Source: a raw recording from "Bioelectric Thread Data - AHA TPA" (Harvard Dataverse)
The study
Fibrin threads seeded with human iPSC-derived cardiomyocytes (WTC-GCaMP6f line) and 5% cardiac fibroblasts are meant to carry excitation between pieces of heart tissue. The collection maps threads alone, with engineered tissues and in a perfused rat heart; trials within a group are not independent samples.

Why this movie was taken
It is one of several raw trials on a thread, here with no stimuli on the recorded trigger channel. Culture in RPMI/B27 is inferred from file names; use of a contraction blocker is not recorded. Four panels show one field. Top: voltage-dye camera (di-4-ANEPPS), raw at left, -dF/F (0-2%) at right, dominated by motion and vibration and not a reliable voltage readout. Bottom: GCaMP6f, raw at left, dF/F (0-32.5%) at right, brighter with higher calcium. Channel identities are inferred. 60 µm per pixel before 2x enlargement; 409 frames of 20 ms, each averaged from 1 ms frames, 0-8.18 s. Change is relative to a running baseline (2 s top, 4 s bottom), lightly smoothed and damped in dim areas. Motion is uncorrected; glow beside tissue can be scattered light.

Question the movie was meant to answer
Without recorded pacing, does the calcium signal in the thread change, and if so when, where and how regularly?

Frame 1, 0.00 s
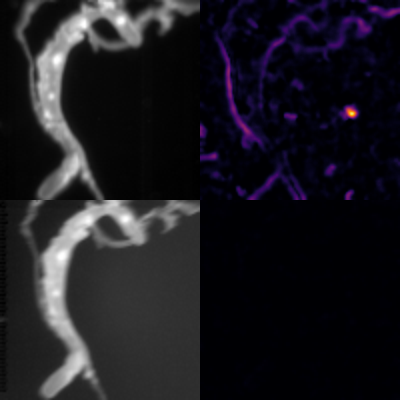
The thread is a millimetre-scale fibrin cable carrying human iPSC-derived cardiomyocytes with a small share of cardiac fibroblasts. It curves through the field, with a loop at one end, a thick branch at the other and a thin strand alongside. In cardiomyocytes generally, an action potential opens L-type calcium channels, the entering calcium triggers further release from the sarcoplasmic reticulum, and the rise drives contraction until SERCA and sodium-calcium exchange clear it. Gap junctions pass excitation from cell to cell, so a well-coupled thread should light up as a travelling or nearly synchronous calcium transient. iPSC-derived cardiomyocytes often fire on their own because they retain immature pacemaker-like currents and have little stabilising IK1; with no stimulus recorded, the movie tests whether these cells do so.

At this moment the thread is between calcium transients, or quiescent: GCaMP6f dF/F is essentially zero along its whole length. The raw GCaMP6f image is bright, but that mostly reflects how much indicator-bearing tissue is present, plus autofluorescence, and a steady calcium elevation would also vanish against the running baseline. The voltage-dye change traces tissue edges and includes a hotspot off the thread, so it probably reports movement or noise rather than depolarisation.

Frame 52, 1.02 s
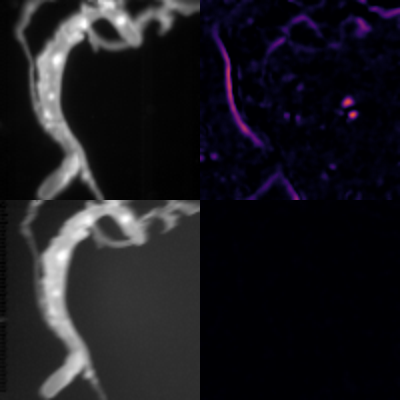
The cardiomyocytes stay quiet through this first second: GCaMP6f dF/F remains near zero along the main cable, loop, branch and thin strand, with neither a local flash nor a travelling front. Calcium transients in iPSC-derived cardiomyocytes usually last several hundred milliseconds, so a thread-wide one is unlikely to have been missed. Still, these cells often beat only about once a second or slower, so this silence fits either a long diastolic interval, with pacemaker-like depolarisation still below threshold, or a thread that is not firing at all. A small response in a few cells could also go undetected at this scale.

The voltage-dye change flickers between opposite flanks of the thread, as expected if the whole thread is rocking slightly sideways. With no accompanying calcium rise, this is probably passive vibration rather than contraction or propagating depolarisation, which strengthens the earlier reading.

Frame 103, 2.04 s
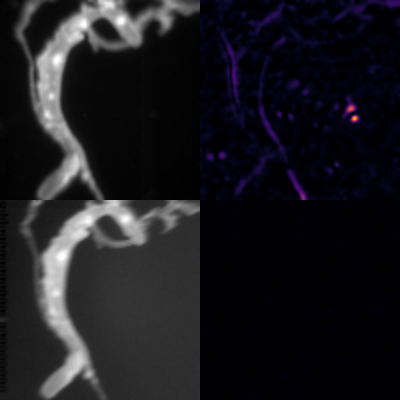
The cardiomyocytes remain without a detectable calcium transient through a second full second: GCaMP6f dF/F stays near zero in the cable, loop, branch and thin strand. Two silent seconds mean that any spontaneous rhythm here is slow, with an interval of at least about 2 s, or absent during this stretch. If some cells do have pacemaker-like currents, one possibility is that they are held below threshold by current leaking through gap junctions into resting neighbours. Low excitability or a cool bath would look the same, and silence alone says nothing about whether the thread could conduct if stimulated.

The voltage-dye change keeps switching between the thread's flanks within a few tenths of a second, with no front advancing along it and no calcium rise following, so motion remains the likelier cause. The strongest signal lies in the cell-free area beside the thread, which cannot be cardiomyocyte depolarisation.

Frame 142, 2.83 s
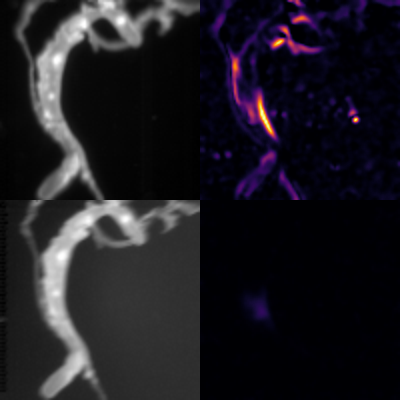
Cardiomyocytes in the lower middle of the main cable are beginning a calcium rise, the first detectable one in this movie. GCaMP6f dF/F is still flat at 2.69 s, a trace appears at about 2.77 s, and by 2.83 s a weak, diffuse patch is present there, while the loop, branch and thin strand stay silent. With no stimulus recorded, this is probably spontaneous activation: a local group of cells may have reached threshold, or excitation may have entered from tissue out of focus. Spontaneous sarcoplasmic reticulum release is another possibility. Whether neighbours will be recruited is not yet clear.

The voltage-dye change strengthens from about 2.3 s, persisting on one flank beside the future calcium patch and at the loop and thin strand. Yet over this interval the cable has not moved beyond its resting wobble, and the unprocessed dye fluorescence on that flank stays within its usual 1% flicker. Depolarisation normally leads calcium by only tens of milliseconds, so this early signal is neither an action potential nor real displacement. It is most likely an artefact of the running baseline, which can include frames on both sides of the moment shown.

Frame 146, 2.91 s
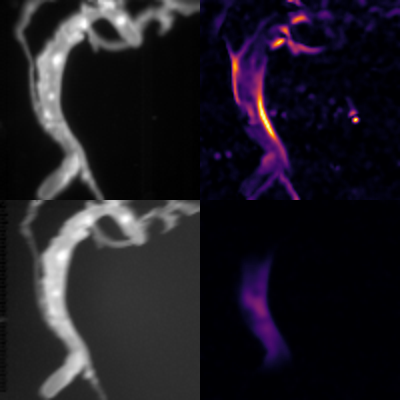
The cardiomyocytes are now passing excitation from cell to cell. From the first patch, the GCaMP6f rise spreads both ways along the main cable, and by 2.91 s it reaches well up the curve and down to the junction with the thick branch. The loop, branch proper and thin strand remain silent. Taking 60 µm per camera pixel, the visible edges advance about 1.1 mm upward and 1.6 mm downward in 80 ms, roughly 1.4-2 cm/s; if the logged 12 mm field spans the panel, these values double. Calcium waves carried only by sarcoplasmic reticulum release move about 0.1 mm/s [PMC8706945], so this is almost certainly an action potential crossing gap junctions and triggering release in each cell. The two-way spread favours a focus within the cable, although entry from out-of-focus tissue is still possible. The calcium is still climbing and no cells are recovering.

A new, diffuse voltage-dye signal fills the cable body alongside the calcium: dye fluorescence falls abruptly by about 0.3-0.6%, at each place within about 20 ms of the local calcium rise. The lower cable has not yet shifted measurably, and leakage from GCaMP6f would brighten this channel, so this part is probably depolarisation. The older edges are still the baseline artefact.

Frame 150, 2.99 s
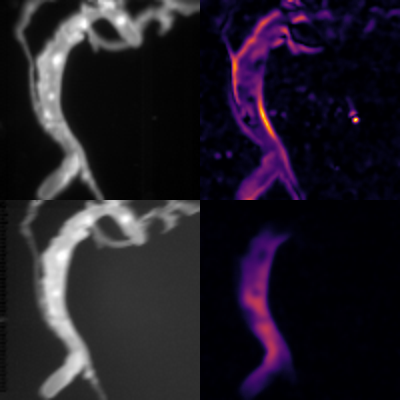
The excitation has now left the main cable and recruited the thick branch. Between 2.95 and 2.99 s the GCaMP6f rise fills the branch from the junction outward to where it leaves the field, while the opposite edge climbs the upper curve to the base of the loop, gaining about 1 mm in 80 ms at 60 µm per camera pixel. That is roughly 1.3 cm/s, much the same as before; the downward edge runs out of the field, so its pace cannot be compared. The junction did not block conduction, and a weaker rise also enters the base of the slender tail below it. Calcium is highest in the lower half of the cable, where the rise began, and is still climbing, with no recovery yet. Two small weak spots coincide with bright clumps in the raw image, probably unresponsive or autofluorescent material. The loop and thin side strand remain silent.

In the branch, a diffuse voltage-dye signal starts together with calcium at about 2.95 s, so it probably includes depolarisation. New outlines along the cable's outer flank mark movement: from about 3.0 s the lower cable begins to shift toward its inner flank, about 200 ms after the first calcium rise there, as expected for the start of contraction.

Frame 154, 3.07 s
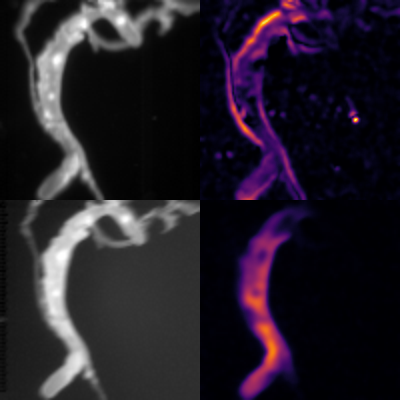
The action potential has now reached the base of the loop and is entering its upper arch, so conduction continues to the far end of the main cable. The GCaMP6f rise appears along the outer edge of the upper curve by 3.03 s and reaches the arch by 3.07 s, gaining about 1.3 mm in 80 ms at 60 µm per camera pixel, close to the earlier pace. It passes around a weak patch matching a bright clump, again probably poorly responsive or autofluorescent. The rest of the loop and the thin strand remain silent.

Behind the front, calcium is still climbing, fastest in the branch and lower cable and already slowing at the focus. Nearly 300 ms after onset, the first cells have not begun to recover. Such a slow rise suits immature cardiomyocytes, whose sparse T-tubules often delay central release, or a cool bath; unsynchronised cells and GCaMP6f kinetics could also slow it.

The voltage-dye change weakens on the cable's inner flank and strengthens on the outer one because the lower cable is shifting toward its inner side. The shift is only about 2 µm so far, but already several times the resting vibration, and it follows the calcium rise, so this is probably contraction.

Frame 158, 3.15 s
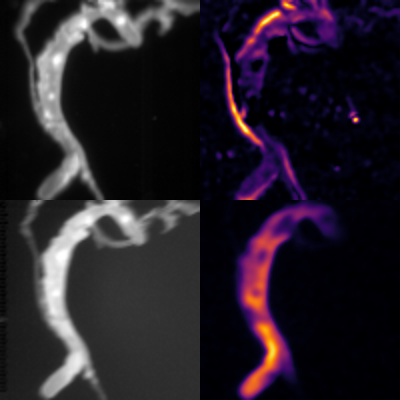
Excitation has passed over the arch of the loop and is now recruiting cardiomyocytes down its far limb. GCaMP6f dF/F crosses the crown by 3.11 s and has spread faintly through most of that limb by 3.15 s, gaining at least 1.2 mm in 80 ms, about 1.5 cm/s at 60 µm per camera pixel. Conduction shows no marked slowing at this distance from the focus, so coupling seems to hold through the bend. The thin side strand shows no clear calcium rise. The loop's slender lower strand brightens faintly all along at once, without following the front beside it, which suggests scattered light rather than its own response.

Calcium is still climbing across most of the tissue behind the front, and the branch, recruited later, is catching up with the lower cable. The focus has levelled off at its peak, about 350 ms after it fired.

A diffuse voltage-dye signal appears in the far limb as calcium arrives, probably depolarisation. It fades in the mid-cable while calcium is still rising there, so contraction or GCaMP6f light leaking into this channel probably contributes to that fading as well as any repolarisation. The thin strand's strengthening edge without calcium suggests the contracting cable is pulling on it.

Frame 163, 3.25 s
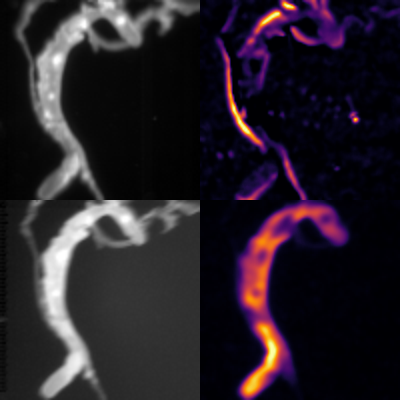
The action potential has now recruited the last dense stretch of the thread, reaching the tip of the loop's far limb by about 3.17 s. GCaMP6f then brightens through that limb without the front going further; the frayed strands beyond show no clear calcium rise, probably because they hold few coupled cardiomyocytes. From the focus to this tip is roughly 5 mm in about 370 ms at 60 µm per camera pixel, near 1.5 cm/s overall, so one activation has crossed the visible cable without conduction block. The faint rim on the loop's lower strand is probably scattered light.

Calcium is still rising almost everywhere, but the first cells have turned: the focus peaked at about 3.15-3.19 s, some 350-400 ms after it fired, and has already lost about a tenth of its signal. There, removal has begun to outweigh release and entry.

The diffuse voltage-dye signal is fading at the junction and in the branch, after the mid-cable, while it strengthens at the far tip. That order suits repolarisation, though movement or optical crosstalk from GCaMP6f could contribute. The strong edges mark displacement: the lower cable has now shifted about 4 µm toward its inner flank, roughly ten times the resting vibration, which fits contraction.

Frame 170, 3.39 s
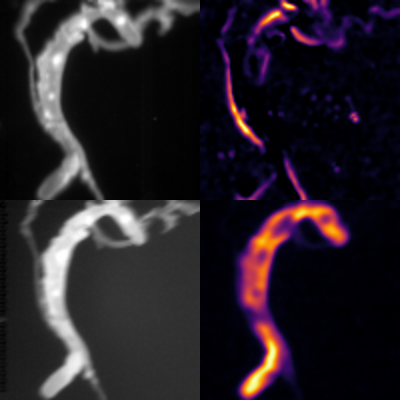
Recovery is now spreading out from the first-activated cardiomyocytes, while later-recruited cells are still climbing. At the focus GCaMP6f dF/F has fallen by almost a third since 3.25 s, the cable just below it by about a fifth, and the tissue above the junction is just past its peak. These cells took roughly 350-450 ms from local onset to peak. Over the same interval the branch reaches the highest level in the thread, and the loop's arch and far limb brighten strongly. Recovery therefore seems to be starting in the order of activation, as expected if SERCA and sodium-calcium exchange begin to outpace release and entry first in the earliest cells. The fall at the focus is too large for a shifting baseline alone. The frayed and thin strands still show no clear calcium response.

The diffuse voltage-dye signal has nearly gone from the branch and is fading in the far limb, about 240 ms after appearing there. That lifetime and its fading order fit repolarisation preceding calcium decay, though movement could mimic both. The persistent bright edges reflect the lower cable, still held near its greatest sideways shift.

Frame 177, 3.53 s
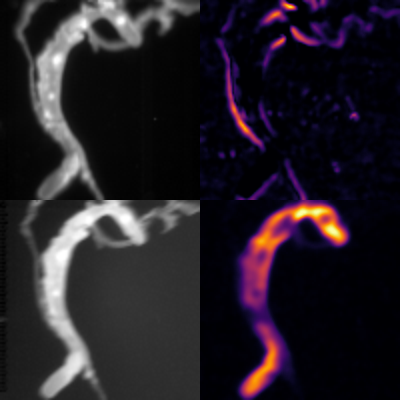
Calcium removal now exceeds release and entry across the early-activated half of the thread, while the last-recruited cells are only now nearing their peak. GCaMP6f falls clearly in the lower and middle cable, and the branch, highest in the thread at 3.39 s, has also turned downward. The upper curve has just begun to fall, and the arch and far limb have risen to become the brightest. This gradient broadly follows activation order and is too large for an artefact of baseline or movement. It is not order alone, however: the branch peaked about 400-450 ms after recruitment and the focus after about 350-400 ms, whereas the arch is only now levelling off at about 440-480 ms and the far limb is still near its peak. Cells there may handle calcium a little more slowly.

The diffuse voltage-dye signal has largely gone, consistent with repolarisation preceding calcium decay. A thin edge returning on the cable's inner flank, as the outer edge weakens, accompanies the start of the lower cable's return: it has lost about a quarter of its sideways shift, probably early relaxation.

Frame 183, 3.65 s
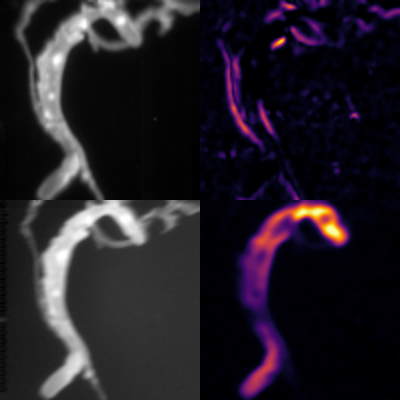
Calcium recovery is now advancing along the thread broadly in the order of activation. GCaMP6f keeps falling in the lower and middle cable, the branch has dropped by about a third in 120 ms, and the upper curve has lost about a quarter. The arch and far limb are holding at their peak, about 480-550 ms after recruitment. The first-activated cells peaked within about 350-400 ms, so these late cells not only start later but also rise for longer. Slower release or weaker early removal there would produce this, as would less synchronous cells within each patch. The smooth decline elsewhere probably reflects SERCA and sodium-calcium exchange outpacing release, with indicator unbinding slowing the apparent fall. No second wave re-excites the recovering cells.

The voltage-dye panel shows edges without a diffuse signal. The lower cable is about halfway back from its sideways shift, so it is relaxing while calcium falls there. The flank lines do not follow that return in proportion, because the running baseline is still raised on the inner side by the preceding movement.

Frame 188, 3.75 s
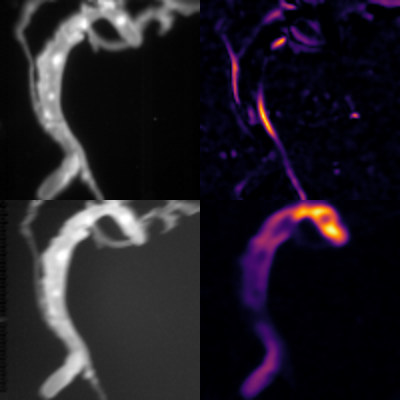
Every recruited part of the thread is now clearing calcium: the arch and far limb, near their peak at 3.65 s, have also begun to dim. In the far limb this starts about 500-550 ms after recruitment, clearly later than the 350-400 ms at the focus. The branch has lost another third of its GCaMP6f signal, the upper curve keeps falling, and the middle cable is down to about a quarter of its peak. Recovery therefore still broadly follows activation order, lengthened at the loop, with SERCA and sodium-calcium exchange probably doing most of the removal. No new focus appears.

The lower cable has now moved back outward almost to its resting position, which suits mechanical relaxation as calcium falls. The voltage-dye change strengthens along its inner flank and the slender strand below it, while fading on the outer flank. The direction is right for outward return, but the inner line is exaggerated: dye fluorescence there is only back near its resting level and looks low because the running baseline includes the contraction.

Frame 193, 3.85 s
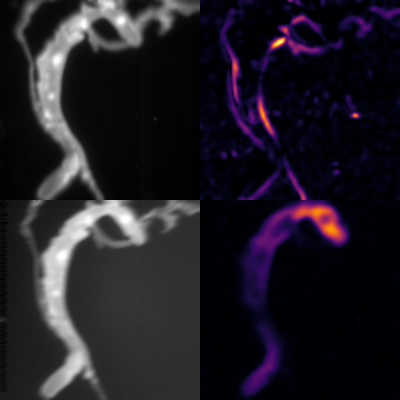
The cardiomyocytes keep clearing calcium along the whole recruited thread, and the place where the wave began is recovering first. About 1 s after onset, GCaMP6f dF/F in the lower middle of the cable is down to about a tenth of its peak, and the rest of the mid-cable is close behind. The branch has lost roughly another third of its signal in 100 ms. The far limb and arch, recruited last, are now clearly falling but remain brightest. Activation order thus still sets most of the recovery gradient, with no second focus. The running baseline may make recovery look somewhat more complete than it is.

The voltage-dye edges change faster than this smooth decline: within about 60 ms a line strengthens along the lower cable's outer flank and another along the branch, while the inner flank weakens only slightly. The cable's actual position has moved by about a micrometre in that time, within its resting vibration, while the inner line still reflects the raised baseline. Rocking on top of an almost completed relaxation therefore explains both flanks, without any change in the thread's width.

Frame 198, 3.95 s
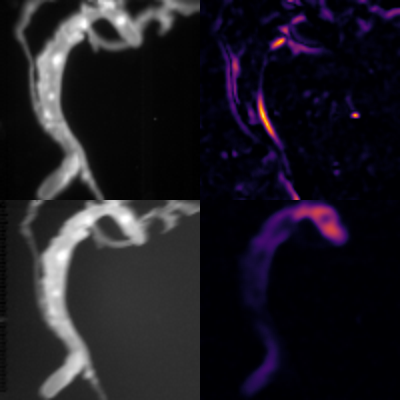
The cardiomyocytes continue clearing calcium, with no sign that the late-recovering end re-excites the rest. The lower middle of the cable is near baseline, the branch and upper curve are still fading, and the arch and far limb lose more than a quarter of their GCaMP6f signal in 100 ms but remain brightest. Their calcium outlasts that at the focus, yet no front returns along the cable. This fits one completed action potential, with the lingering signal probably reflecting slow removal by SERCA and sodium-calcium exchange plus indicator unbinding, rather than continued firing.

The voltage-dye lines along the branch and the lower cable's outer flank fade within the same 100 ms, and the line on the slender lower strand switches sides, as expected from small rocking. The lower cable is back at its resting position, so its contraction has ended. The inner-flank line strengthens even though dye fluorescence there is close to rest, which again points to the running baseline rather than movement.

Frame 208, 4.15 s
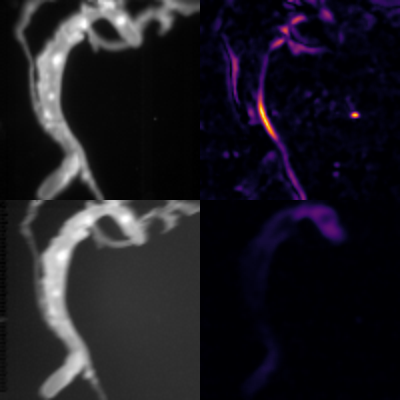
The last-recruited cardiomyocytes are now clearing calcium quickly: GCaMP6f dF/F in the arch and far limb falls by roughly half in 200 ms, while the branch and upper curve fade to a trace and the lower middle of the cable stays near baseline. No cells fire again, so the thread is returning to rest after one propagated activation.

The arch is now about 1.05 s past its recruitment, an age at which the focus had fallen to about a tenth of its peak, yet it still holds more than a fifth of its own. Late recruitment cannot explain this, because ages since local onset are being compared. The branch, also recruited late, was nearly as far recovered as the focus at that age, so the slowness is regional. Cells in the arch and far limb may release for longer or have slower SERCA and sodium-calcium exchange; differences in background fluorescence or the running baseline could contribute a little.

The voltage-dye line on the lower cable's inner flank persists while calcium falls, but dye fluorescence there is at its resting level and the cable has not moved. It is a baseline artefact of the earlier contraction, with fainter lines elsewhere from vibration, and not renewed depolarisation.

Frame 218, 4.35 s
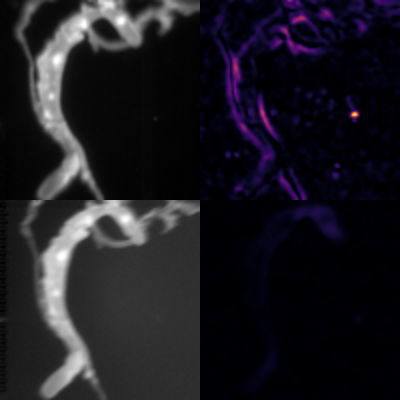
The last-recruited cardiomyocytes have now cleared most of their calcium, so the thread is almost back to diastole about 1.5 s after the focus fired. GCaMP6f in the arch and far limb drops by roughly half again in 200 ms, much as in the previous interval. Such a roughly proportional decline suits SERCA and sodium-calcium exchange removing calcium, with indicator unbinding, and argues against continuing release there. Only traces remain in the branch and main cable, and no new focus appears although the early-activated cells have been near baseline for about half a second.

The voltage-dye signal fades on the lower cable's inner flank as the running baseline loses the contraction, while the outer flank and thin strand brighten after about 4.29 s with a small sideways rock of the cable. A faint diffuse signal also fills the branch around 4.21-4.29 s without any calcium rise. Dye fluorescence in the branch is at its resting level then, so this too is a baseline effect. It differs from the abrupt fall that travelled with the calcium front, and does not count against reading that fall as depolarisation.

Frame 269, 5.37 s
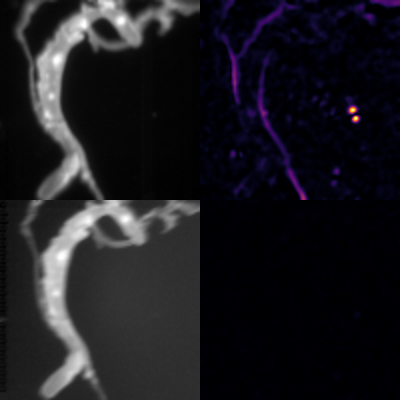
The cardiomyocytes have returned to diastole throughout the recruited thread. GCaMP6f keeps fading in the arch and far limb, is only a trace by 4.69 s and is essentially gone by about 4.85-5.03 s, roughly 1.7 s after the far limb was recruited. The 4 s running baseline, still raised by the transient, could hide a small residue. The thread then stays silent, with no afterwave or local focus. About 2.5 s after the first activation, most cells have probably regained excitability, so the silence more likely reflects a missing trigger than refractoriness. Any rhythm must be slower than about one beat per 2.5 s; one activation cannot show whether it is regular.

The voltage-dye edges still alternate between the inner and outer flanks over a few tenths of a second after calcium has gone, so the thread is rocking or vibrating without firing. This rocking is small: the sideways shift during the calcium transient was roughly ten times its typical size and lasted as long as the transient, so contraction remains the best reading of that shift.

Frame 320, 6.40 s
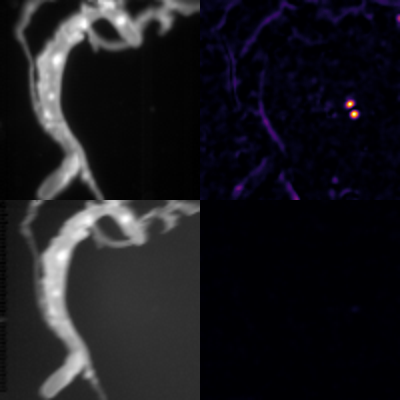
The cardiomyocytes stay in diastole for another second: GCaMP6f dF/F remains essentially flat through the cable, branch and loop, with no local focus or new front. About 3.6 s have now passed since the single activation began, so any rhythm must be slower than about 17 beats per minute. Most cells have had ample time to recover excitability, so they probably lack a trigger. Slow pacemaker-like depolarisation may still be below threshold, or the first beat may have been an isolated event.

The voltage-dye lines still wax and wane along the cable flanks, branch and strands without any calcium rise, again favouring motion. The cell-free hotspot pair follows a faint speck that drifts about 0.2 mm during this second at 60 µm per camera pixel, so the earlier off-thread signal was probably a floating particle. Its drift suggests the bath fluid is moving, which could also rock the thread without contraction.

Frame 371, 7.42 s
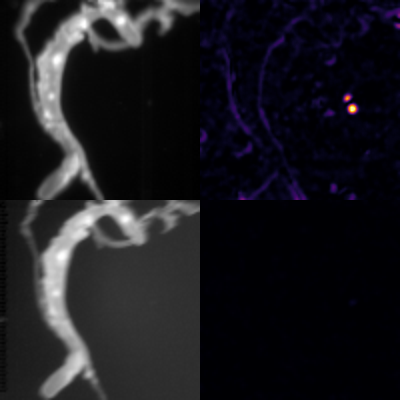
The cardiomyocytes remain in diastole: GCaMP6f dF/F stays flat through the cable, branch, loop and strands, with no local rise or front. About 4.6 s have passed since the single activation began, so any regular rhythm must be slower than about 13 beats per minute. That is slow for spontaneously beating iPSC-derived cardiomyocytes (30-60 beats per minute in 3-week fibrin-based patches [PMC5705709]), which makes an isolated, sporadic trigger more likely, though a very slow focus remains possible. The running baseline could hide a small response, but not another thread-wide transient like the first.

The only spot in the calcium panel lies off the thread and tracks the drifting particle, so it is not cellular calcium. The voltage-dye edges keep swapping between the cable's flanks while both the calcium signal and the thread's overall form stay steady, again indicating small motion. The particle drifts about 0.2 mm steadily in one direction while the thread rocks every few tenths of a second, so bath flow alone, which I suggested, explains the rocking less well than vibration.

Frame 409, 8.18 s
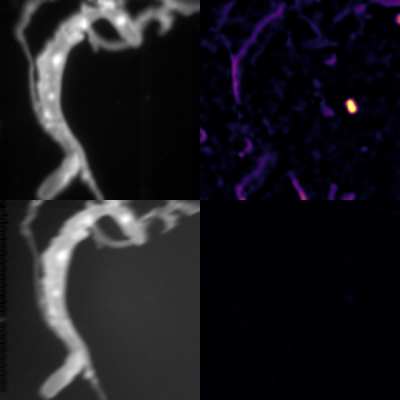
The cardiomyocytes stay in diastole to the end of the recording: GCaMP6f dF/F remains flat through the cable, branch, loop and strands, with no local rise or front. Without a recorded stimulus, the thread therefore shows one clear activation in 8.18 s. It began in the lower middle of the cable at about 2.8 s, crossed the dense tissue at roughly 1.5 cm/s at 60 µm per camera pixel (about 3 cm/s if the logged 12 mm field spans one panel), and cleared by about 5 s. The remaining silence puts any regular rhythm below about 11 beats per minute, but a single event cannot establish regularity. Coupling was good enough to carry an impulse through the dense tissue, so what the thread probably lacks is a frequent trigger; whether that one came from a pacemaker-like group, spontaneous calcium release or out-of-focus tissue remains open.

The voltage-dye edges keep changing flanks, and a diffuse signal fills part of the branch at 8.18 s without calcium. Dye fluorescence has been drifting down slowly there, and the running baseline is least reliable at the end of the record. This is unlike the abrupt fall that accompanied the calcium front, which remains the likelier trace of depolarisation.

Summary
Cardiomyocytes in the fibrin thread act as a coupled excitable cable: an action potential probably crosses gap junctions, and each cell then releases and clears calcium. GCaMP6f stayed flat until about 2.7 s. By 2.83 s a patch in the lower middle of the main cable began to rise, with no stimulus recorded. The rise spread both ways, filling the thick branch by 2.99 s and reaching the tip of the loop's far limb by about 3.17 s, roughly 1.5 cm/s at 60 µm per camera pixel (about 3 cm/s if the logged 12 mm field spans one panel). That is far faster than calcium release alone spreads, about 0.1 mm/s [PMC8706945], but slower than the 20-25 cm/s of well-developed engineered ventricular tissue [PMC6946709, PMC5705709].

Calcium peaked about 350-400 ms after onset at the focus but about 480-550 ms in the arch and far limb, then fell broadly in activation order, presumably through SERCA and sodium-calcium exchange. The focus was near baseline by 3.85 s, the far limb by about 5 s. The thread then stayed silent to 8.18 s. The lower cable shifted sideways by about 4 µm from 3.0 to 3.75 s, roughly ten times its resting vibration, so it probably contracted. Voltage-dye fluorescence in the tissue fell by 0.3-0.6% along with the calcium front, probably depolarisation; most other voltage-panel signal is vibration, contraction or running-baseline artefact.

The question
Yes, the calcium signal changes without recorded pacing, but only once. The frames answer when and where clearly: flat at 2.69 s, a patch in the lower middle cable at 2.83 s, two-way spread at 2.91-2.99 s, arrival at the far limb's tip by about 3.17 s, staggered decay at 3.53-4.15 s, and silence from about 5 to 8.18 s. Regularity is answered only partly. Any steady rhythm must be slower than about 11 beats per minute, but one event gives no interval. Three neighbouring unpaced trials also show one activation each in 8.18 s, starting at about 5.1, 6.4 and 6.0 s, which supports rare firing but still gives no interval. Whether the trigger was truly spontaneous is also open, because out-of-focus tissue or an unrecorded stimulus could have started it.

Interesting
1. The arch and far limb have longer calcium transients: later local peaks and half-width about 0.7 s, against less than 0.6 s at the focus and branch. The same ranking recurs in the three neighbouring trials, including one where the branch fired after the loop, so it is regional rather than a result of activation order. Confidence is fairly high for the difference, low for its cause. Pacing from either end and caffeine pulses would separate longer release from slower removal.

2. The focus lies in a stretch with small transients (about 15% dF/F, against about 40% in the branch). In the neighbouring trials firing also starts in the middle or lower-middle cable, once at this same spot, and in one of them the cable below this stretch fired about 0.4 s late. It may hold fewer cardiomyocytes or more fibroblasts, which would both lighten the load on a trigger and make conduction fragile. Confidence is moderate that it is weak, low for why. Troponin, vimentin and connexin-43 staining would show the composition.

3. The thin side strand and frayed strands showed no clear response while dense tissue fired. The loop's slender strand brightened by about 4-6%, but with the timing of the whole thread, so probably from scattered light; the slender tail below the junction showed a weak, early rise near its base that may be its own. Confidence is low, because these signals are small. Higher-magnification imaging with local stimulation, then staining, would distinguish these possibilities.

